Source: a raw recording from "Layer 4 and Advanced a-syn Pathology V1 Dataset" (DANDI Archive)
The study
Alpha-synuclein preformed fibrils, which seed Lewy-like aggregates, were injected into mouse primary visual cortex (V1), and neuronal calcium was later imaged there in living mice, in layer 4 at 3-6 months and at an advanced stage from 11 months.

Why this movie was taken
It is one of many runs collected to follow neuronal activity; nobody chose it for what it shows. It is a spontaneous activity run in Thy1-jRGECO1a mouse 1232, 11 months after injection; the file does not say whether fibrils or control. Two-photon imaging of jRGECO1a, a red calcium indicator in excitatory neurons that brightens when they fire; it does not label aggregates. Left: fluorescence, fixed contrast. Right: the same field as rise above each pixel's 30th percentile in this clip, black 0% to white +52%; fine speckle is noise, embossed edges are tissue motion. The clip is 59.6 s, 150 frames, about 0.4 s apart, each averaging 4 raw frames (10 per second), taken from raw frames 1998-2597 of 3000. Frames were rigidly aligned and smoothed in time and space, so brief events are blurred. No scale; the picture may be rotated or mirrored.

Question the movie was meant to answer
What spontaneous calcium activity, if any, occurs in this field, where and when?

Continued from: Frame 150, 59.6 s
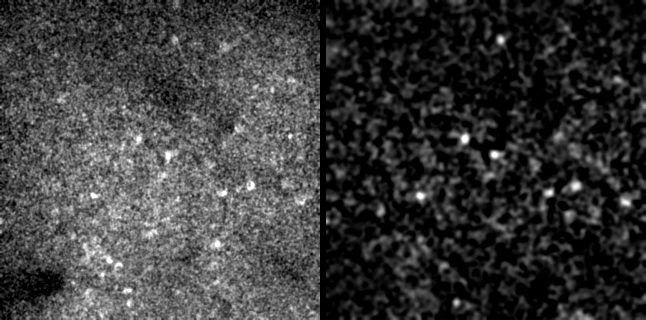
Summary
In this patch of mouse V1, firing lets calcium into excitatory neurons and brightens jRGECO1a; as calcium clears, the signal halves within about 0.1-0.4 s [PMC6181368, PMC4846379], so longer rises mean continued firing, refocusing or smoothing. With no stimulus set, activity probably reflects recurrent and thalamic input and the animal's state.

Throughout the clip a few neurons fired in short, staggered bouts. Almost none were raised at 5.2-5.6 s. Small groups of about four to seven were raised together at 15.2, 22.0, 33.2-34.0, 52.0-53.2 and 54.8-55.2 s, no more than independent bouts would give by chance. One neuron near the dark patch was active at 0.4-3 s and again in repeated bouts between 28 and 42 s. At 46.8-48.4 s the whole field dimmed by up to 12%, so the blank activity picture then is not proof of silence.

The brain probably sat at one depth before 8 s, from about 28 to 42 s and from about 46 to 57 s, and at a slightly different one from about 9 to 25 s. It was displaced further near 8.4, 26, 42.4-45.6 and 57.6-59.6 s, with briefer departures at 13.4 and 19.4 s, and this exchanged the visible cells.

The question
Sparse, spontaneous calcium activity occurs across the field, mostly in single somata, with no field-wide burst or travelling wave. The movie answers the question partly. The best evidence for firing is change while the resting cells hold still: the edge neuron at 6.8-8.0 s, the central neuron at 14.8-18.0 s, the soma beside the vessel band at 22.0 and 24.4 s, the near-patch neuron's bouts at 28-42 s, the group at 33.2-34.0 s, the cells at 51.6-55.6 s and the compact cell at the band's end at 56.4-57.2 s. The pair beyond the band and the edge group at 42.8 and 57.6 s are probably focus effects. Smoothing hides exact onsets, and silent or out-of-focus cells cannot be counted. A fibril effect cannot be judged.

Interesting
1. Four neurons between the vessel band and the dark patch are raised together at both 15.2 and 22.0 s, with the focus steady. Their activity is more correlated from 9 to 25 s than time-shifted versions of itself, so they could share input as a small ensemble. Confidence is low to moderate, because they were chosen after seeing the overlap. By contrast, the pair beyond the vessel band comes up near 0, 28, 46 and 59.6 s, each time the image is changing depth or resembles such a change, so its apparent coupling is probably an effect of focus. A longer run, with volumetric imaging, would test both.

2. Some of the brightest cells show little rise while the focus is steady. They could have high resting calcium, autofluorescent lipofuscin, or jRGECO1a accumulated in lysosomes, which in other work raises resting signal and lowers the response [PMC4846379]. The large soma is bright partly for another reason: it brightens further at each depth shift. I am sure of the pattern but not the cause. Lifetime or spectral imaging and later histology, including phospho-synuclein staining, could separate these.

3. Background rises accompany the depth shifts near 8, 26, 42-45 and 57 s, and the same happens in another run from this mouse. In a run from a different mouse, similar background rises occur with the image in register, so shared activity can raise the background without a shift. Bouts of movement or arousal could drive both here. Axial shifts of several micrometres are known during such imaging in behaving mice [PMC7318612]. Confidence is moderate to high for the association and low to moderate for neural drive. Recording running and pupil size alongside a calcium-insensitive marker would test it, and would also show whether the dimming at 47 s follows such a bout.

